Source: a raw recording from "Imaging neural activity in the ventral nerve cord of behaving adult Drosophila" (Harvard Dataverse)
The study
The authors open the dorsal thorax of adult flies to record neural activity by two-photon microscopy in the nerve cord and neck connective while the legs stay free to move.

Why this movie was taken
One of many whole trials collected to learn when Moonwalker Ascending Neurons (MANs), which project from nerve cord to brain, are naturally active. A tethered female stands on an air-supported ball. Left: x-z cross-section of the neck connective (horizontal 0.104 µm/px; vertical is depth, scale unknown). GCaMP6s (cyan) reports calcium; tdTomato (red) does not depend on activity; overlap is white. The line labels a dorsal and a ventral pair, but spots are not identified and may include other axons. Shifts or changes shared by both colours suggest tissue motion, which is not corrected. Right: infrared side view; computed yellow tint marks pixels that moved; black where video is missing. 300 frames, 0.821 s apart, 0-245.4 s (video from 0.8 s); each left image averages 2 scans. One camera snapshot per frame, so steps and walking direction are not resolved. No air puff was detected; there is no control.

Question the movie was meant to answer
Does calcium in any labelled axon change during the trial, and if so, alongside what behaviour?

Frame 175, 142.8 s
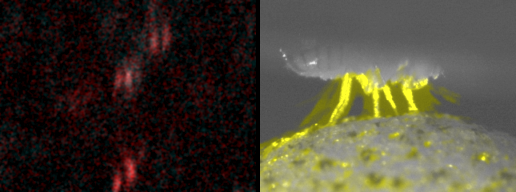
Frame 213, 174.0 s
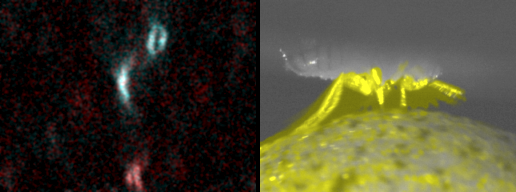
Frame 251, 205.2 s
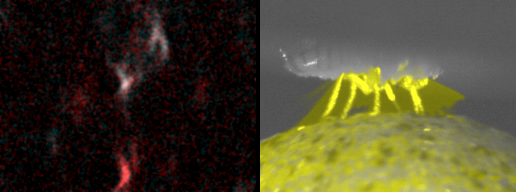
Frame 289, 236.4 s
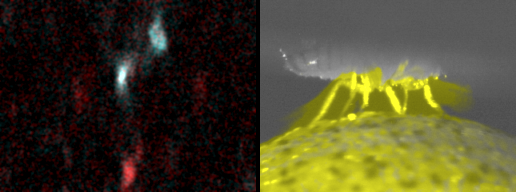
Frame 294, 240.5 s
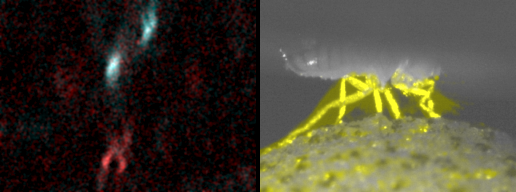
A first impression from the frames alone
Paired axons start firing when ongoing ball movement briefly slows, not when it is fastest. Seen: during nearly continuous ball turning, GCaMP6s in both axons jumps without a matching tdTomato rise in the same scan as a brief slowing or the next one (about 143.6, 152.7, 158.4, 173.2 and 213.4 s). Fast, blurred ball motion at 205.2 s goes with reduced calcium. Inference: a slow moment may mark a switch between kinds of leg movement, such as reversing or pushing the ball, and firing may begin with the new kind. Known: the literature cited in the notes reports stronger responses of these neurons to ball pushing and backward walking than to forward walking. The timing was noticed after the fact, and one snapshot per scan cannot show direction.

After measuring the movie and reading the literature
Moonwalker axons fire at lulls, not fastest movement
In this recording of a fly turning a ball, calcium in a pair of axons running from nerve cord to brain rose at or just after 14 of 34 brief slowings but only 1 of 50 moments of greatest ball movement, although most slowings brought no rise.

Moonwalker Ascending Neurons carry signals from the leg-controlling nerve cord to the brain. The first reader noticed that, while a fly kept turning the ball, calcium in the paired axons jumped at brief lulls and not when movement was greatest. What the lulls are cannot be settled here, because neither ball direction nor leg action can be recovered from these frames.

The observation is correct. At all five quoted moments, ball movement is down in the same frame as the calcium rise or the one before, without a matching red rise. Over the whole trial, rises came at or just after 14 of 34 slow-but-moving frames, 15 of 72 middling frames, 1 of 50 fast frames and 0 of 26 still frames. The change in calcium relates negatively to movement one frame earlier (r=-0.42), also in frames the reader did not choose (-0.37). It survives choosing pixels by red alone.

It is a tendency, not a rule. Twenty of 34 slowings bring no rise, and 7 of the 24 largest rises have no slowing.

Two parts of the claim fare differently in the other movies. A dearth of rises in the fastest frames is found in every movie, 3 of 106 frames across three flies, and resting frames give none (0 of 152). A preference for slow over middling movement is found only in the two trials of this fly; it is absent in a second fly (5/17 vs 6/31) and reversed, not significantly, in a third (5/15 vs 10/19). Averages triggered on slowings, including those ending in a stop, did not exceed chance in the other three movies.

The likeliest meaning is a change of leg action. The source paper reports that dorsal MAN events accompany back-and-forth ball rotations when all six legs push, and a later paper reports stronger MAN activity in pushing and backward walking than in forward walking. A push that jerks the ball to and fro could look like a slowing at 0.82 s. Larger tissue shifts around rises fit a push; ball height in this movie does not support it.

A brake on forward walking is the more novel reading, suggested by activation experiments and simulation. Against it, most slowings bring no rise, complete stops rarely do (3 of 36), and the slowing comes with or before the rise.

The finding is real in this movie, partly repeats, and mostly follows from published tuning. What is left is the near absence of firing onsets in the greatest movement, and in one fly a preference for lulls. The paper's Fig. 3d, which I could not see, may already show it.

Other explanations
1. Backward-walking onset passing through zero velocity (about 17%). For: MANs respond to backward walking. Test needed: signed velocity; not available.
2. Braking signal (about 15%). For: activation was proposed to arrest forward walking; simulated MAN activity suppresses walking-promotion neurons. Against: the dip comes with or one frame before the rise, complete stops rarely carry one (0/2, 0/5, 3/14, 0/15), and most slowings carry none. Sync of about one frame and GCaMP6s lag leave order open.
3. Simple absence of firing in fast forward walking, with slowings nothing special (about 12%). For: slow is not above middling in 2 of 3 flies, nor inside the claimed window. Against: slow beats middling in both fly-3 trials.
4. General movement-onset signal (about 3%). For: starts from rest carry rises in 1/5, 4/4, 5/21 and 4/21. Against: long walking with low calcium (38, 139, 100, 56 frames).
5. Tissue motion or focus (about 3%). For: tissue shifts grow at these moments and red intensity is not wholly flat (-0.23 whole-region in main). Against: red-only masks and whole-region ratios give the same lag -1 result (-0.41, -0.42); ventral-pair ratio -0.05; multi-frame decay.
6. After-the-fact selection: rejected for the slow-fast contrast, which holds in held-out frames (7/21 vs 0/29).

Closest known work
Nearest: PMC6197219 (opened in part). Same line and archive; dMAN events with bimodal rotations and pushing. What is left as new: rises are nearly absent in the largest-movement frames (3/106) and, in one fly, favour brief slowings; neither is stated in the passages read.
PMC10076225 (opened at passages): MANs encode pushing and backward walking more than forward walking. This largely predicts few rises in fast forward walking; the passages read give mean activity per behaviour, not timing against slowing.
PMC11446846 (opened at passages): simulated MAN activity suppresses walking-promotion neurons; no MAN recording in the passages read.
Bidaye 2014 (not opened; cited in PMC6197219): MAN activation lengthens backward walking, perhaps by arresting forward walking.

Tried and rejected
Could the processing produce it? There is no projection: the left image is a single x-z section averaged over 2 scans, which doubles moving spots and blurs order but does not make a colour-specific rise. About 0.04% of GCaMP pixels in the upper region are clipped, which would blunt rises. Red-only and whole-region masks give the same main-movie result, so the brightness-chosen mask is not the cause. The tint sums movement over 0.82 s, so a to-and-fro jerk could pass for a slowing; this is not excluded. The five examples were picked by eye; held-out frames keep the slow-fast contrast.

Rejected: firing at rest or full stop (0/152 still; 3/36 stops). Chance in the main movie. Calcium level tracking movement (r=-0.09; -0.14, -0.45, -0.11 in the others).
Came out null or against: ball height; blur inside the window; slow vs middling in the window, in held-out frames alone, and in flies 4 and 2; slowing-triggered averages in all three other movies; tint and blur measures in fly 2 (all lags); mean ratio change at matched calcium in fly 2, negative after slow frames too (-0.075). With raw GCaMP alone, slow vs middling in main is p=0.064.
Several measures, lags and thresholds were tried without correction for multiple tests.

